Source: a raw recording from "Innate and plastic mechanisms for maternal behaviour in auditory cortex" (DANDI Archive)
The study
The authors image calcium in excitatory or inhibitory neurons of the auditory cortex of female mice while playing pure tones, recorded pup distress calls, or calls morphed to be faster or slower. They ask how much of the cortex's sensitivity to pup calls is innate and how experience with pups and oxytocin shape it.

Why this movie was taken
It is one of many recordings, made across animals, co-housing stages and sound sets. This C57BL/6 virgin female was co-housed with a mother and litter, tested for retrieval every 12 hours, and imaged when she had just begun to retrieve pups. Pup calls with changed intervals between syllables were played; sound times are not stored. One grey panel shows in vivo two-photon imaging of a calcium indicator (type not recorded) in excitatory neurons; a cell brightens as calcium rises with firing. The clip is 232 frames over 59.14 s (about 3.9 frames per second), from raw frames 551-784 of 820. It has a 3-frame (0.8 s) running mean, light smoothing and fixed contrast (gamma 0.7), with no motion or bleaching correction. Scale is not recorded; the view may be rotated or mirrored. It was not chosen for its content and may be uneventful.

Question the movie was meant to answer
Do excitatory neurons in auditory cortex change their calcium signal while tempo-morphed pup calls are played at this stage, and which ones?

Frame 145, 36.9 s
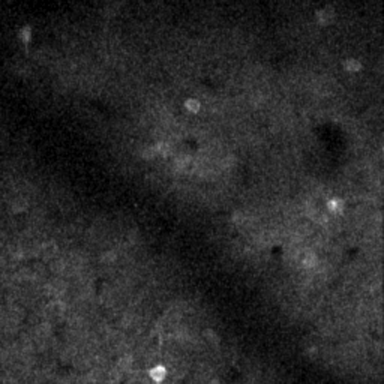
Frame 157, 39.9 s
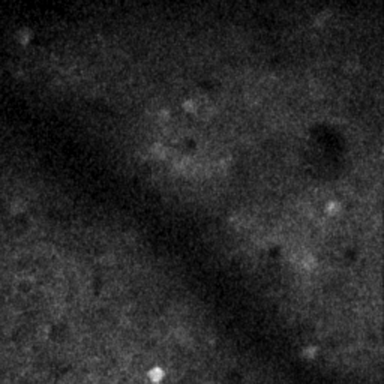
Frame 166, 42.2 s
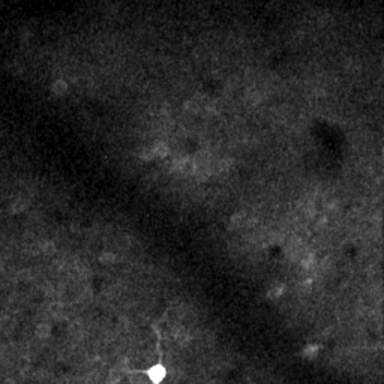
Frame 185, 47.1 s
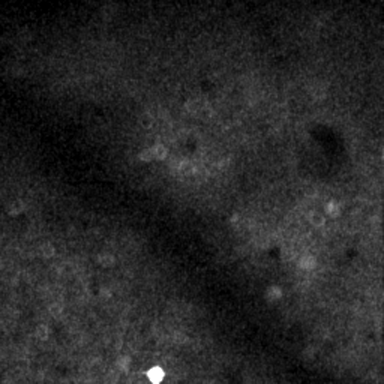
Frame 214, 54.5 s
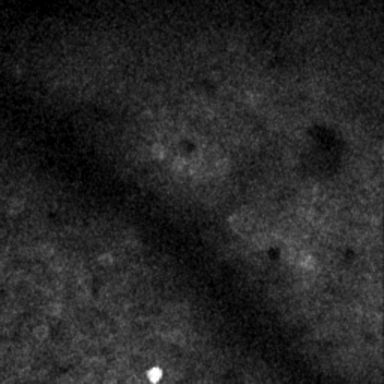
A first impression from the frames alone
One excitatory neuron holds very high calcium for about 14 s after two progressively stronger bursts. Seen: the neuron fires at about 26.4 s, more strongly at 36.6 s, then stays at or near the display ceiling from 40.5 to about 54.5 s and falls in steps. Other transients here decay with time constants near 2 s, so slow clearance alone fits poorly. The rise and fall also argue against a permanently filled, unhealthy cell. The stimulus is brief call syllables, so so long a load is unexplained. Inference: repeated drive by call trains, a persistent firing state, or unusual excitability, including early pathology. The true time course is hidden by display saturation.

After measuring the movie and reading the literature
Neuron's branches flash while its body stays bright
During one auditory-cortex neuron's roughly 14-second bright spell, which is cut off by the display limit, two of its branches flashed together four times, so repeated bursts were part of it, but the cell body itself may have stayed highly active in between.

Three decisive tests could not be run: the unclipped raw trace, alignment to sound, and electrical recording. One that could be run came out against the simplest story: the unclipped halo of the cell body does not rise and fall with the dendritic pulses.

The observation itself stands for one cell in one epoch. The neuron is quiet to 26 s, fires at 26.4 and more strongly at 36.6 s, sits at the display ceiling from 40.7 to about 51 s, and falls in steps. The rise is real, with a halo estimate around twice the ceiling, though that estimate is rough.

The dendrites are not clipped. Between 40.5 and 51 s all four apical pulses (41.5, 45.8, 48.4, 49.9 s) have a partner in a second dendrite within 0.26 s. The two traces correlate at 0.73, against a null 95th percentile of 0.43, and the focus index does not follow them. The flashes are visible by eye. So repeated strong events, most simply spike bursts, occurred inside the block. That they are bursts is inference.

They do not show that the soma fell silent between. Dendrites faded faster than the soma in four of four other transients of this cell and in one other neuron. From 37.4 to 38.9 s the soma stays bright while the apical dendrite is dark, and later soma steps at 53.8 and 57 s have no clear apical flash. The flat soma may thus be overlapping calcium from bursts 2-4 s apart, with slow clearance or indicator saturation, or true sustained firing. I favour the first at about 0.6 and give the second about 0.25.

Could the processing have made it? The fixed contrast limit creates the flat top and hides the time course. The 3-frame mean blurs about 0.8 s and cannot create pulses 1.5-4 s apart in two dendrites. The excerpt (raw frames 551-784 of 820) ends before full recovery. Drift of 1-2 pixels overlaps the first pulse, not the other three.

The same cell shows a long clipped epoch in one of two sister recordings; two of five movies overall have an epoch of about 10 s or more. Sound drive is untested.

The record and abstract do not mention this, and the paper could not be opened. The nearest opened work describes sparse, strongly bursting auditory-cortex cells after sound learning. What remains new is a long cluster in a single cell, so I score it low.

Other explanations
1) Sustained somatic firing between the bursts. For: halo stays high and does not pulse; soma holds 37.4-38.9 s with a dark dendrite. Against: nothing measured excludes it; bursts are present as well. About 0.25. 2) One burst at 40.5 s with slow clearance or indicator saturation alone. For: R2 0.90 with a 12-20 s decay. Against: three later pulses in both dendrites, and decay of 2-3.7 s after 50 s. About 0.05 alone; saturation as a contributor is likely and would also hide pulses in the halo. 3) Focus or movement. The focus index stays 0.71-0.75 and does not follow the pulses (r -0.12 and -0.31), shifts under 0.3 px at 46-50 s. But drift of 1-2 px overlaps 41-45 s, so the first pulse is less safe than the other three. About 0.04. 4) Early pathology or abnormal excitability. Against: it returns towards rest, and both sister recordings show ordinary baseline. Not excluded. About 0.05. 5) Display artefact alone: explains the flat top, not the rise, the unclipped rim or the dendrites. About 0.01. Sound drive is a question of cause compatible with several of these: no sound times, and no consistent population period (z at most 3 among about 100 lags).

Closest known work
Nearest paper opened: PMC10703882 (passages), with PMC7459331 (passages): sparse auditory-cortex layer 2/3 cells with strong bursts and large calcium signals after sound learning, which also burst spontaneously (about 0.02-0.08 Hz). Same: sparse excitatory cells with very large calcium events around sound learning. Differs: 50 ms trained sounds, known sound times, patch-verified; the passages read report no 10-14 s cluster. What is left as new: only a long cluster in one cell in one epoch. PMC11452489 (passages): plateau depolarisations with spikes drive strong calcium signals in culture, but half-width about 0.3 s. PMC6974354 (abstract only): coupled soma and dendrite calcium in awake visual cortex. PMC11630621 (abstract only): persistent firing of layer 2/3 cells in prefrontal slices under cholinergic drive, a lead for rival 1.

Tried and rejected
My first reading, that the block is mainly separate bursts, was narrowed after the halo test failed and after dendrites proved to clear faster than somata. Left dendrite alone: rejected, a neighbour near x~123, y~362 lights up and the trace follows global brightness (r 0.63; apical 0.42). First attempt at the second-neuron control used wrong coordinates and was redone. Exponential fits cannot separate slow clearance from more bursts. Onset autocorrelation peak at 12.5 s in two movies not convincing against shifted nulls. Ceilings of the sister movies are not comparable. Not run because impossible here: unclipped raw trace, alignment to sound, electrical recording.

